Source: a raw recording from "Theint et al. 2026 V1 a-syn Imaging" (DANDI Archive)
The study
Lewy body dementias involve alpha-synuclein aggregates in cortical neurons and impaired visual perception. The authors inject primary visual cortex (V1) of Thy1-jRGECO1a mice with alpha-synuclein pre-formed fibrils, which seed aggregates, or a control solution, then image the awake mice through a cranial window over the following months, during spontaneous activity or drifting gratings.

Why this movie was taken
It is one of many recordings made to compare neuronal activity between treatments and over time. Mouse 123, awake and head-fixed, faces a black screen 8 months after injection; the file does not say which injection it received. Two-photon imaging, V1 upper layers, 200 µm deep. jRGECO1a (shown in grey) brightens when neurons and their processes fire; aggregates are not reported. Left: fluorescence. Right: dF/F against each pixel's 30th percentile in this clip, black 0% to white +62%; faint flickering grain is photon noise. Pixels 1.1 µm. The clip is a 59.6 s excerpt of a longer recording (10 Hz, 4 raw frames averaged, 0.4 s per frame), rigidly aligned and smoothed; depth motion remains and bleaching is uncorrected. No timed stimulus. It was not chosen for its content and may be uneventful.

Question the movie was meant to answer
What spontaneous activity, if any, do neurons and processes in this field show, where and when?

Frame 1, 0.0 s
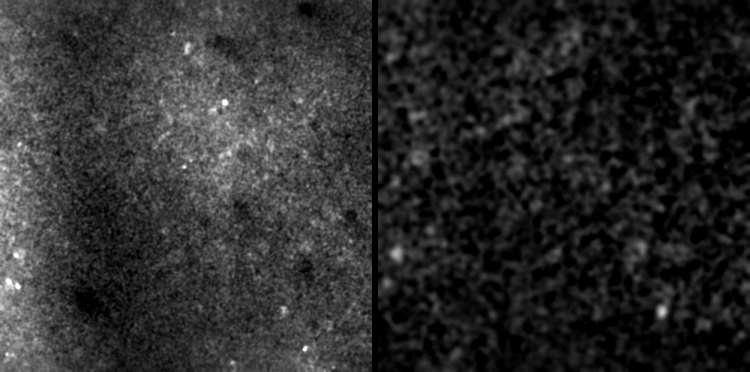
Layer 2/3 of this mouse's visual cortex is mostly quiet as the clip opens, with perhaps two small sites active. At 200 µm depth, excitatory neurons sit in a dense neuropil of dendrites, axons and synapses. When they spike or receive strong input, calcium enters through voltage-gated channels and NMDA receptors, binds jRGECO1a and brightens it; pumps then clear the calcium, and the signal fades within a few tenths of a second (half-decay 0.11 to 0.18 s after visual responses in Thy1-jRGECO1a lines, PMC6181368). Before a black screen, any firing should come from ongoing cortical and thalamic input and from arousal or movement, which the recording tests without timed drive. Alpha-synuclein aggregates, if this mouse has them, could alter that firing but are invisible here.

The neuropil glows diffusely and few cell bodies stand out, as expected if resting calcium is low. Small dark patches are probably vessels or unlabelled cells, and the broad dim band is probably the shadow of a surface vessel. Only two compact spots rise clearly above baseline dF/F, each matching a small bright structure, probably a process or part of a soma. Other bright puncta show no comparable rise, so their brightness is not evidence of firing; they may be lysosomal jRGECO1a, known from other work (PMC4846379), or lipofuscin. The close-up region shows only noise-level grain.

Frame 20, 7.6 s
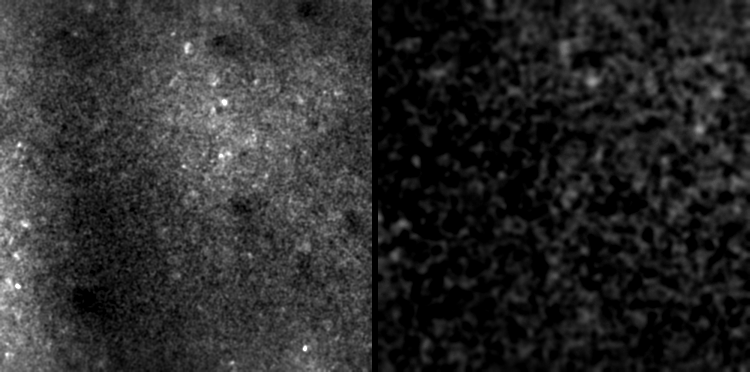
Layer 2/3 pauses, becomes broadly active, then settles into sparse, local signals. The neuropil sinks about 8% below baseline at 1.2 s, reaches 18% above it by 2.4 s and is back near baseline by 3.2 s. All parts of the field move together, as expected if dendrites and axons share input; stimulus-independent neuropil fluctuations in other V1 recordings are coherent over at least 200 µm (PMC5519560). The baseline is a low point of a fluctuating signal, so a lapse in shared input could carry the neuropil below it. The unlabelled dark profiles keep their place, so a focus shift is possible but not needed.

Several soma-sized sites brighten locally. One at lower right rises at 2.0 s, peaks at 2.4 s and fades by 3.2 s. Another, in the upper centre, jumps about 50% above its surroundings at 3.6 s, after the neuropil has settled, and falls by roughly half in each of the next two frames. It brightens again at 5.2 to 5.6 s, when two other sites are also raised. Abrupt onset and graded decay fit bursts of spikes, making these tentative but better firing candidates than the opening spots. By 7.6 s the tissue is again mostly quiet.

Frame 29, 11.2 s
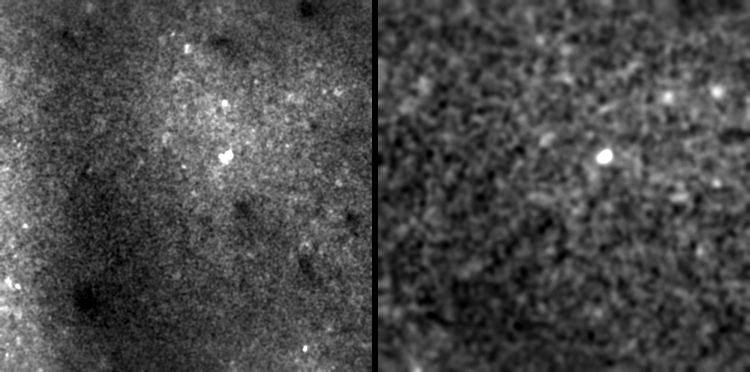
Layer 2/3 brightens broadly at 8.0 to 9.2 s and again at 11.2 s, and a structure in the centre of the field gives a strong but ambiguous candidate calcium transient. It shows mainly as small puncta until 10.4 s, begins to gain at 10.8 s and by 11.2 s is about 9 µm wide and at the top of the dF/F scale, while a bright neighbour barely changes. A burst of spikes could load a small soma with calcium this quickly. However, the tissue pattern around it is unusually distorted at 11.2 s, so a local shift could have brought it into focus. A fall over a few tenths of a second while its neighbours stay put would favour firing.

One site in the upper part of the field is raised at 8.0 s, stronger through 8.8 to 9.2 s, low from 9.6 to 10.4 s, and back at 11.2 s. Its activity broadly follows the neuropil, which is 16% above baseline at 8.4 s, at baseline at 10.0 s and 17% above at 11.2 s, so shared input, perhaps arousal-linked, probably contributes, though motion could too. A short chain of puncta near the lower edge at 8.4 to 8.8 s and a single site at 10.4 s are briefer, probably individual processes.

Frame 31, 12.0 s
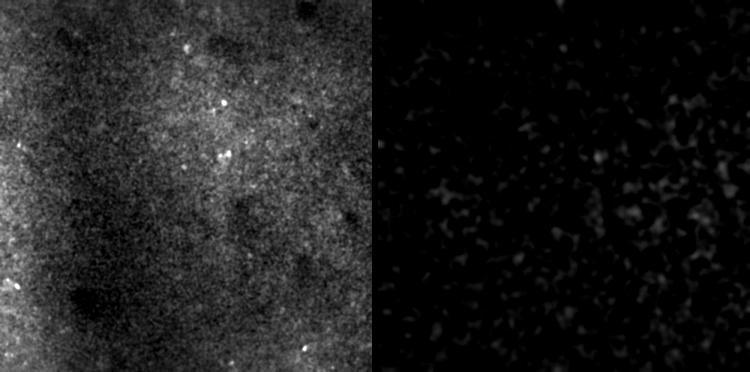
The central structure dims over 0.8 s, as a soma or dendrite clearing calcium after a burst would, although the disturbed tissue pattern at 11.2 s leaves its firing unproven. At 11.6 s it is smaller yet still far above its surroundings, while several bright puncta nearby hold steady. By 12.0 s only a trace remains in dF/F, and the structure again resolves into separate small puncta. A stepwise loss over two frames suits jRGECO1a, which clears within a few tenths of a second.

The neuropil falls too, first mainly in the lower field at 11.6 s, then about 4% below baseline by 12.0 s. Such a field-wide fall could be shared input to dendrites and axons switching off. Baseline is a low level of a fluctuating signal, so dropping below it does not by itself require motion. One punctum near the left edge disappears as another appears, so a small shift of the imaged plane may add to the fall. The two upper-right sites had already faded by 11.6 s, so they are probably brief transients in processes, or part of the same shift.

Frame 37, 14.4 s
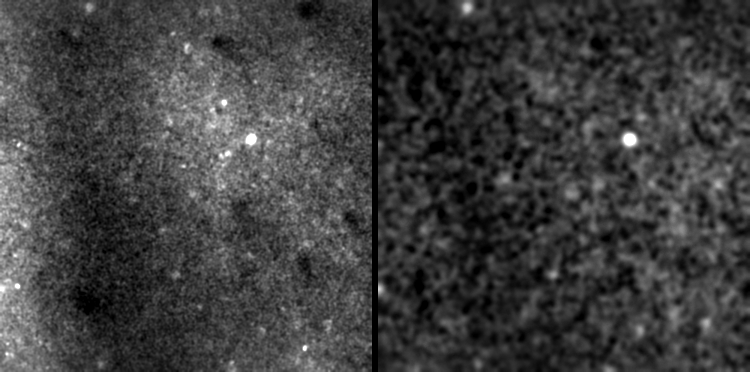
A single neuronal cell body near the field centre brightens abruptly at 14.4 s, the clearest candidate for firing so far. It lies beside the paired puncta that formed the 11.2 s candidate but is separate from them, and those puncta do not rise with it. At 14.0 s it is faintly visible as a ring, the form of a soma with jRGECO1a excluded from the nucleus; within one 0.4 s frame it becomes a saturated disc about 12 µm across. That speed and size fit calcium flooding a soma during a burst of spikes. The tissue pattern around it is undisturbed, and a soma of this size changes little in brightness when displaced a few microns (PMC7318612), so an object merely entering the focal plane is the less likely explanation.

The neuropil stays below baseline through 12.4 s, partly recovers, dips at 13.2 s, then climbs to 12% above baseline at 14.4 s. The soma thus fires, if it does, as shared, perhaps arousal-linked, input rises around it. A second spot appears at the top edge. A graded decay while neighbours hold steady would strengthen the case.

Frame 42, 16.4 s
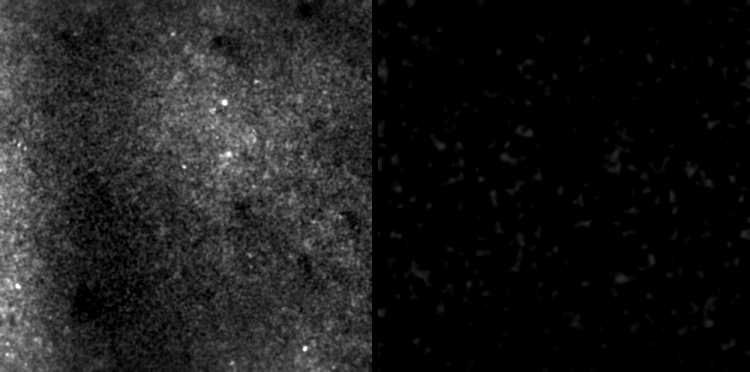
The soma that brightened at 14.4 s dims over about 0.8 s, as calcium clearance after a burst would, which supports firing. About half of its local signal remains at 14.8 s and a fifth at 15.2 s, while nearby puncta hold steady. In Thy1-jRGECO1a mice the indicator's half-decay is only 0.11 to 0.18 s (PMC6181368), so this fall is not too fast for it.

A dimmer site below and to the right of centre may be a process handling calcium. It rises through 15.2 s, peaks at 15.6 s, weakens at 16.0 s and is nearly gone by 16.4 s, so its rise opposes the falling neuropil, but it is only a few times the noise. A stronger site below the central pair lasts from 14.8 to 15.2 s and is lost by 15.6 s.

The neuropil peaks 16% above baseline at 14.8 s, then sinks to 6% below it by 16.4 s. Fading shared input to dendrites and axons could produce this whole decline; a depth shift could add to it, but the unlabelled dark profiles keep their place and outline.

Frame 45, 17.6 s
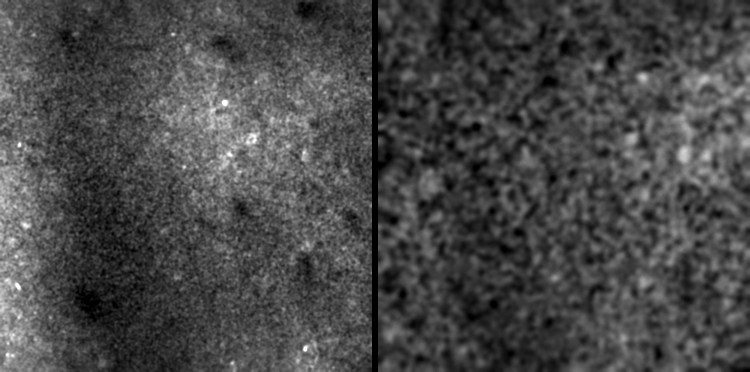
Layer 2/3 swings from its dimmest state to a broad brightening within 0.8 s, most simply a synchronous calcium rise in the neuropil. The neuropil sinks to 8% below baseline at 16.8 s, begins to recover at 17.2 s and is 16% above baseline by 17.6 s. The rise is strongest on the right side of the field. Shared, perhaps arousal-linked, input to dendrites and axons would produce such a rise. The unlabelled dark profiles keep their outline while the labelled tissue around them brightens, so a change of focus is not required, though a small tilt could add to it.

Within this rise, the soma that brightened at 14.4 s stands out again as a ring at 17.2 and 17.6 s, about 20% above its surroundings. A site to its right also gains, and a brighter one joins beside it at 17.6 s. They could be somata or processes loading calcium, but their gain over the rising neuropil is modest. Whether they outlast the neuropil will be informative.

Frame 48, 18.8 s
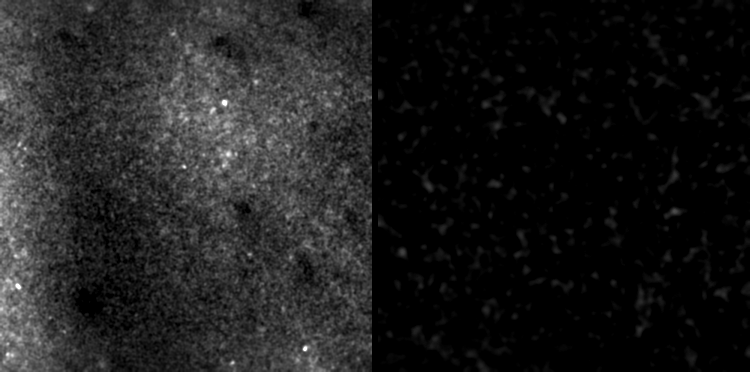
Layer 2/3 loses its broad brightening and drops to 4% below baseline by 18.8 s, while a few local sites hold on slightly longer than the neuropil. The neuropil has already dimmed by about half at 18.0 s, with its strongest remaining signal near the lower edge, holds at 18.4 s, then falls almost everywhere by 18.8 s. Shared input to dendrites and axons switching off could explain both steps; a left-edge punctum dims too, so a small depth shift may contribute.

The soma's ring breaks into faint puncta at 18.0 s and then fades with the neuropil. A site to its right keeps its local signal at 18.0 s, when the neuropil has halved, and loses it by 18.4 s, weak evidence of calcium handling of its own.

At 18.4 s new sites appear near the upper centre, at the upper right as a pair, and toward the left. The upper-centre one is the best candidate: it jumps to nearly 40% above its surroundings, keeps about two-fifths of that at 18.8 s and is gone by 19.2 s. The left one rises and fades over 18.0 to 18.8 s. Both time courses fit brief bursts, while the brightest central punctum holds.

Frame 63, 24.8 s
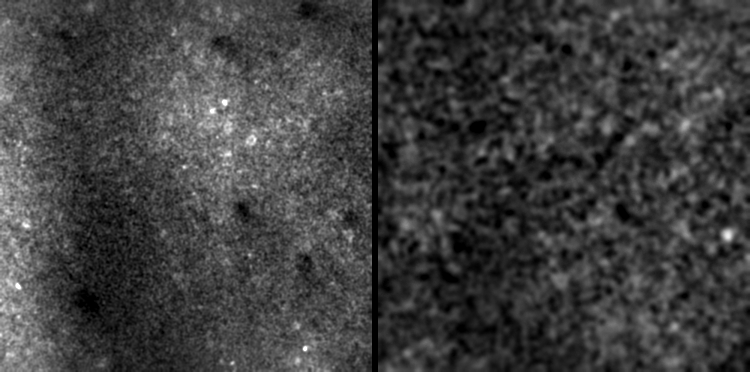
Layer 2/3 passes through three broad brightenings separated by dim states, the pattern expected of intermittent shared input to the neuropil. The neuropil is 10% above baseline at 19.2 s, sinks to 6% below by 20.4 to 20.8 s, recovers first in the lower right at 21.6 s and more widely by 22.8 s. It falls again by 23.6 to 24.0 s and is 12% above baseline at 24.8 s. Regional calcium entry into dendrites and axons could give the changing pattern; a slight tilt of the imaged plane could add to it.

Two compact sites behave like brief bursts. One in the upper right begins at 22.8 s, reaches 50% above its surroundings at 23.2 s and is nearly gone by 23.6 to 24.0 s. A small soma or process near the right edge starts faintly at 24.0 s while its surroundings are dim, then builds through 24.4 s to well above the raised neuropil at 24.8 s, as calcium loading during sustained firing might produce. Left-edge sites are also briefly raised.

At 24.8 s the ring of the central soma stands out again, with weak dF/F. One of the paired puncta nearby also brightens, so a small focus change there is possible.

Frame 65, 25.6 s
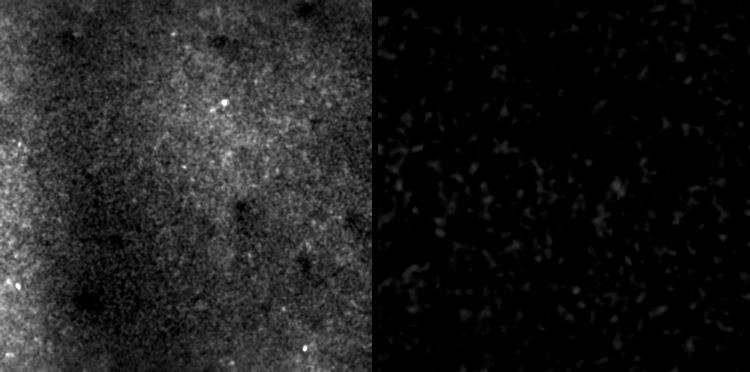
Layer 2/3 loses its broad brightening in two steps, as it would if shared input to the neuropil ended. The neuropil falls to 4% above baseline at 25.2 s and 5% below it by 25.6 s. Clearance of calcium from dendrites and axons can account for this, since jRGECO1a follows calcium within a few tenths of a second. The central soma's ring is lost by 25.2 s, and one of the paired puncta nearby fades then partly returns while its partner holds, so a small focus change may contribute there.

The right-edge process or small soma remains the best local candidate. After building through 24.0 and 24.4 s to its peak at 24.8 s, it keeps over four-fifths of its local signal at 25.2 s, while the neuropil has lost most of its rise, and a quarter at 25.6 s. This graded rise and fall, with undisturbed tissue around it at the peak, fits a burst lasting several hundred milliseconds followed by calcium clearance. A left-edge site has a clear signal only at 25.2 s, too brief to say more than that it could be a short burst.

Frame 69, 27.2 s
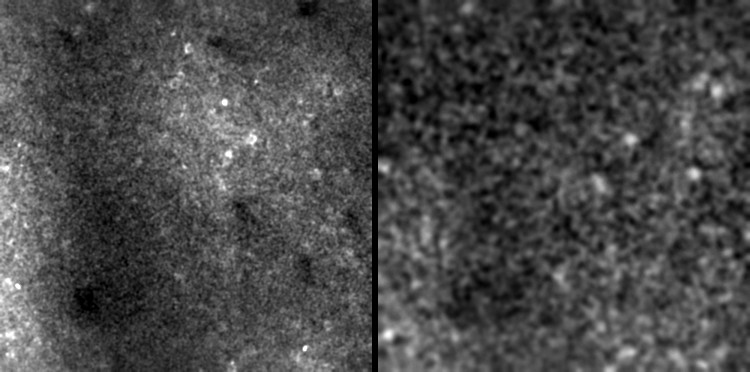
Layer 2/3 recovers from its dim state in stages and is broadly active by 27.2 s, most simply through calcium entering dendrites and axons under shared input. The neuropil rises slightly on the left at 26.0 to 26.4 s, then across the lower right at 26.8 s, and reaches 17% above baseline by 27.2 s, strongest in the lower field. The unlabelled dark profiles show no change in edge sharpness beyond frame noise, so there is no sign that refocusing drives the recovery, though a slight tilt could produce a similar order.

The central soma again stands out as a ring at 27.2 s, about 30% above its surroundings, with several sites to its right and a pair at upper right. One upper-right site and one right-hand site rise by similar amounts. They are probably somata or processes firing together with the neuropil, although repeated refocusing is not excluded. A left-side site rises at 26.4 s, before the main brightening, and is lost by 27.2 s, making it a modest candidate for independent process activity.

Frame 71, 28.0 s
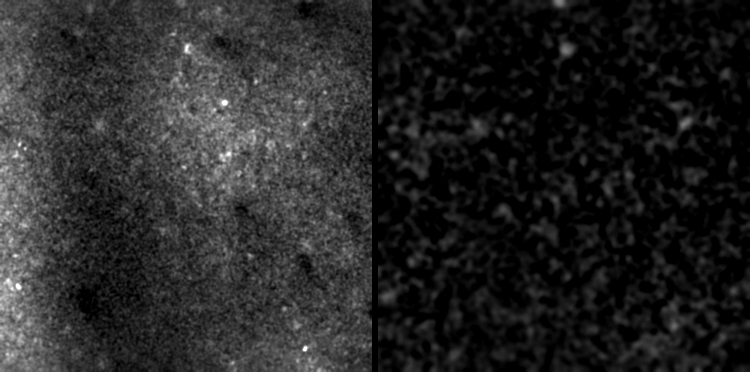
Layer 2/3 loses its broad brightening within 0.8 s and returns to baseline, as it would if shared input stopped and calcium cleared. The neuropil halves by 27.6 s and is close to baseline by 28.0 s. The unlabelled dark profiles keep their place, and their edges vary little beyond frame noise, so a depth shift is not needed for the fall. The central soma's ring keeps some signal at 27.6 s and is gone by 28.0 s, a graded loss that fits jRGECO1a's decay over a few tenths of a second.

The right-hand sites fade with the neuropil, but a small process just below the central pair holds most of its local signal at 27.6 s before losing it by 28.0 s. That lag is weak evidence of calcium handling of its own. A site near the lower edge peaks at 27.6 s and nearly disappears. At 28.0 s an upper-central structure and a faint, wider profile on the left, perhaps a soma, exceed the quiet neuropil; the upper-central one has been gaining slowly since about 26.4 s, which slow depth drift or sustained calcium could both produce.

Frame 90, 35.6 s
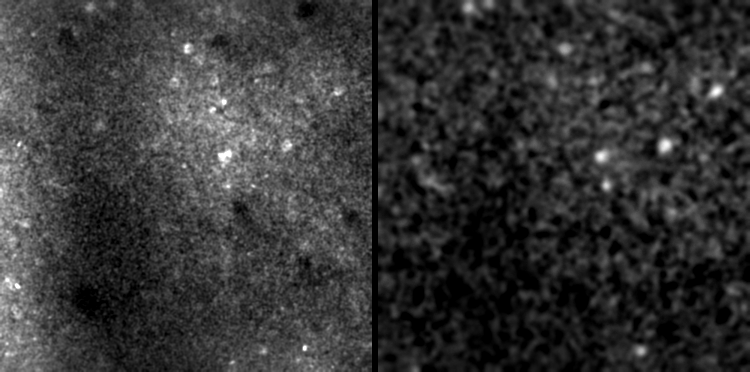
Layer 2/3 keeps alternating between dim and brighter states, and several cell bodies brighten repeatedly, most strikingly one in the upper centre. The neuropil is 13% above baseline at 30.0 s, low from 31.2 to 32.4 s, up at 33.2 s, low at 34.0 s and 13% above again at 35.2 s. The last two rises favour the upper field, so regional input could drive them.

The upper-centre soma, a ring about 9 µm wide, stands out from 30.4 s, peaks about 60% above its surroundings at 34.0 s, when the neuropil is below baseline, drops by half at 34.4 s and recovers at 35.2 s. Firing independent of the neuropil explains this better than a field-wide focus change. Part of the central pair is also raised at 30.4 to 31.2 s and at 35.6 s. A soma to its right builds through 35.2 s to a peak at 35.6 s after an earlier signal at 33.2 s, and a neighbour near the upper centre brightens at 34.8 to 35.6 s.

The upper-central structure seen at 28.0 s stays raised throughout, even when the neuropil is lowest. That is long for a single burst, so slow depth drift or sustained calcium are both possible.

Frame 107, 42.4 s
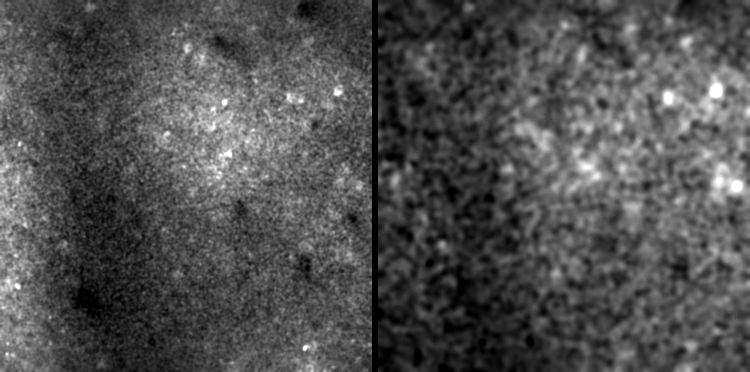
Layer 2/3 falls to its dimmest state, then enters the longest active period so far, and successive cell bodies brighten within it. The neuropil is 6 to 8% below baseline from 36.8 to 37.6 s, jumps to 19% above it at 38.4 s, stays raised until 40.4 s, is back at baseline by 41.2 s and climbs again to 19% by 42.4 s, mainly on the right. A plateau of about two seconds is what sustained shared input, perhaps arousal-linked, would give.

The upper-centre soma is already about 50% above its surroundings at 37.6 s, while the neuropil is lowest, so it is not simply following the field. The central ring-shaped soma brightens at 38.0 to 38.4 s and then fades gradually. A soma below the centre, about 10 µm across, rises at 38.4 s, peaks about 60% above its surroundings at 38.8 s, halves by 39.2 s and is nearly gone by 39.6 s, a clear calcium-like time course. A right-hand site follows at 39.6 s. The upper-right site seen at 35.6 s is raised at 40.0 s and from 41.6 to 42.4 s, joined then by a neighbour and a right-edge pair.

The upper-central structure loses its sustained signal between 36.0 and 36.8 s; slow drift or the end of sustained calcium remain possible.

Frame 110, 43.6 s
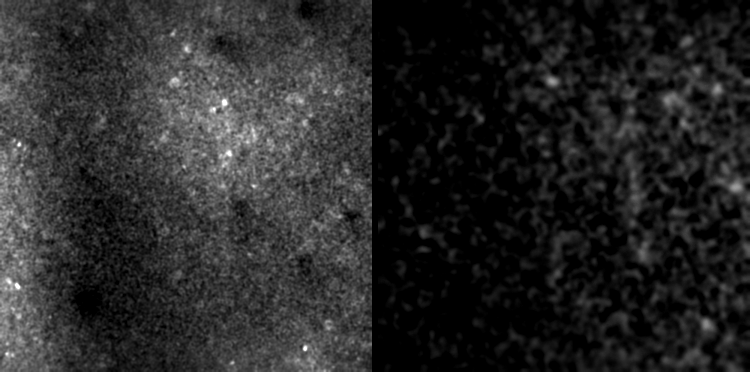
Layer 2/3 loses its upper-right brightening step by step, and several local sites fade as calcium clearance predicts. The neuropil stays raised through 42.8 s, falls at 43.2 s and by 43.6 s is near baseline on the left and still slightly raised on the right. Shared input ending region by region could produce this. The rounded profile above the centre that becomes visible again at 43.6 s lies where the upper-centre soma was active at 30 to 37 s, so it may be that cell firing again rather than a new plane.

Of the two upper-right sites, the inner one peaks at 42.8 s and declines gradually, keeping about half its local signal at 43.6 s. The outer one is bright at 42.4 s, nearly absent at 42.8 s and bright again at 43.2 s. jRGECO1a in these mice clears with a half-decay of 0.11 to 0.18 s (PMC6181368), so separate bursts could nearly achieve this, but local motion could too. The right-edge pair spreads into a small cluster at 42.8 s, then fades stepwise, leaving a trace at 43.6 s, again as clearance would. A left-side site is bright only at 43.2 s, too brief to interpret.

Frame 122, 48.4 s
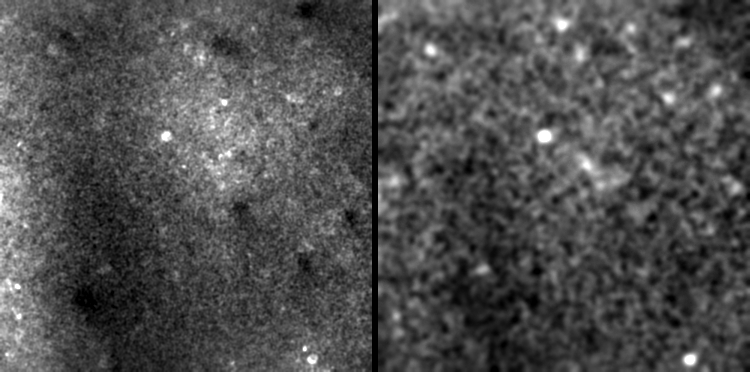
Layer 2/3 sinks to a dim state, then brightens across the whole field, and one soma left of the central pair gives the strongest local signal of this interval. About 11 µm across, it first brightens at 44.0 s, some 45% above its surroundings, and fades through 44.4 s to a trace by 44.8 s, while the neuropil falls below baseline. It has little signal until 47.6 s, rises at 48.0 s and saturates at 48.4 s. Two bursts of spikes fit both time courses, the first with almost no neuropil rise. The upper-right cell is bright at 44.0 s as well, again over quiet neuropil.

The neuropil is 10% above baseline at 45.6 s, when the central ring-shaped soma reappears, falls to 5% below by 46.8 s, and climbs through 47.6 s to 19% above at 48.4 s. Shared input to dendrites and axons probably drives much of this, though one of the central pair dims at 48.4 s, so some shift is possible. A ring near the lower right, about 11 µm across, brightens sharply with it while the punctum beside it holds steady, favouring a soma loading calcium over a change of focus. The upper-right pair also returns at 48.0 to 48.4 s.

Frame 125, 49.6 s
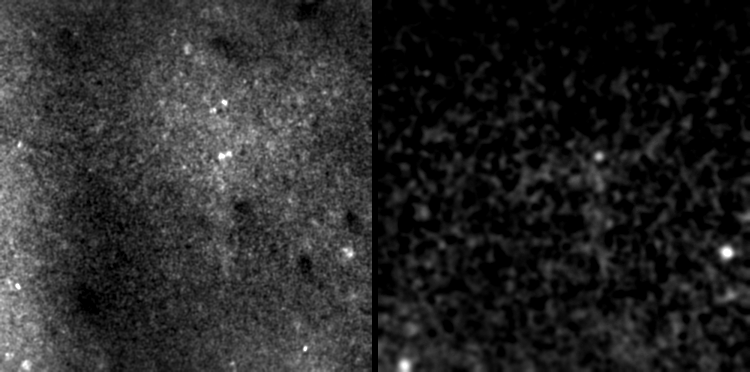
Layer 2/3 falls back to baseline, and the cells that brightened at 48.4 s dim as calcium clearance predicts. The soma left of the central pair keeps about a quarter of its local signal at 48.8 s and almost none by 49.2 s; the lower-right ring keeps about a third and is then gone, while the punctum beside it holds. With the half-decay of 0.11 to 0.18 s measured in Thy1-jRGECO1a mice (PMC6181368), such falls are ordinary, so both remain good candidates for spike bursts. Their fall while the neuropil is still raised at 48.8 s also separates them from the field.

The neuropil falls at 49.2 s and is about 2% above baseline by 49.6 s, lowest in the upper field. Shared input ending could explain this; both central puncta sharpen as it dims, so a small shift may add to it. A left-side process, bright at 48.8 s, leaves a trace at 49.2 s. At 49.6 s a right-edge cell, about 10 µm across, jumps nearly 70% above its surroundings over quiet neuropil, with the tissue around it undisturbed. It is among the clearest candidates for firing independent of the field. A lower-left site brightens at the same time.

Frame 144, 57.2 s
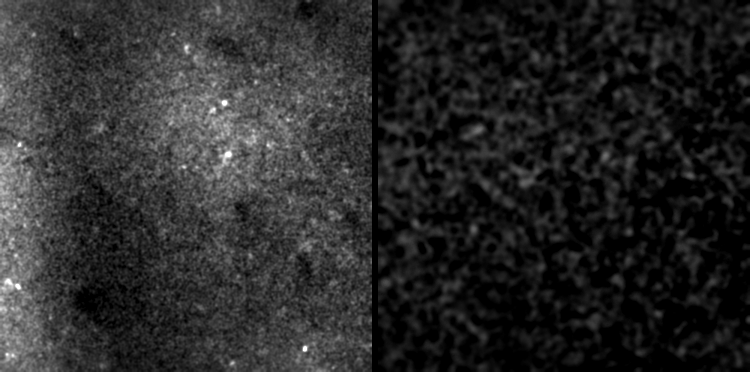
Layer 2/3 shows one clear neuropil rise and a weaker one in this interval, with several brief local signals. The right-edge cell keeps about a third of its signal at 50.0 s and is gone by 50.4 s, and the lower-left site fades in the same way; with the tissue around the cell undisturbed at its peak, calcium clearance after a burst is the simplest reading.

The neuropil is 7% below baseline at 50.0 s and again low at 52.0 s, as when shared input lapses everywhere at once. It rises to 13% above baseline at 53.2 s, strongest in the upper field, and more weakly at 56.0 s. The soma below the centre that was active at 38.8 s brightens again at 52.8 s, with weaker signal in the frames on either side. A process right of the upper centre stands out at 53.6 s.

The strongest local signal after the first moments is a lower-right site: it rises at 54.8 s, reaches nearly 50% above its surroundings at 55.2 s and has nearly gone by 55.6 s, with the neuropil only slightly raised. Firing of single cells independent of the field could explain this. By 57.2 s only a faint left-side profile, perhaps a process, exceeds the neuropil, and one central punctum is bright without its partner.

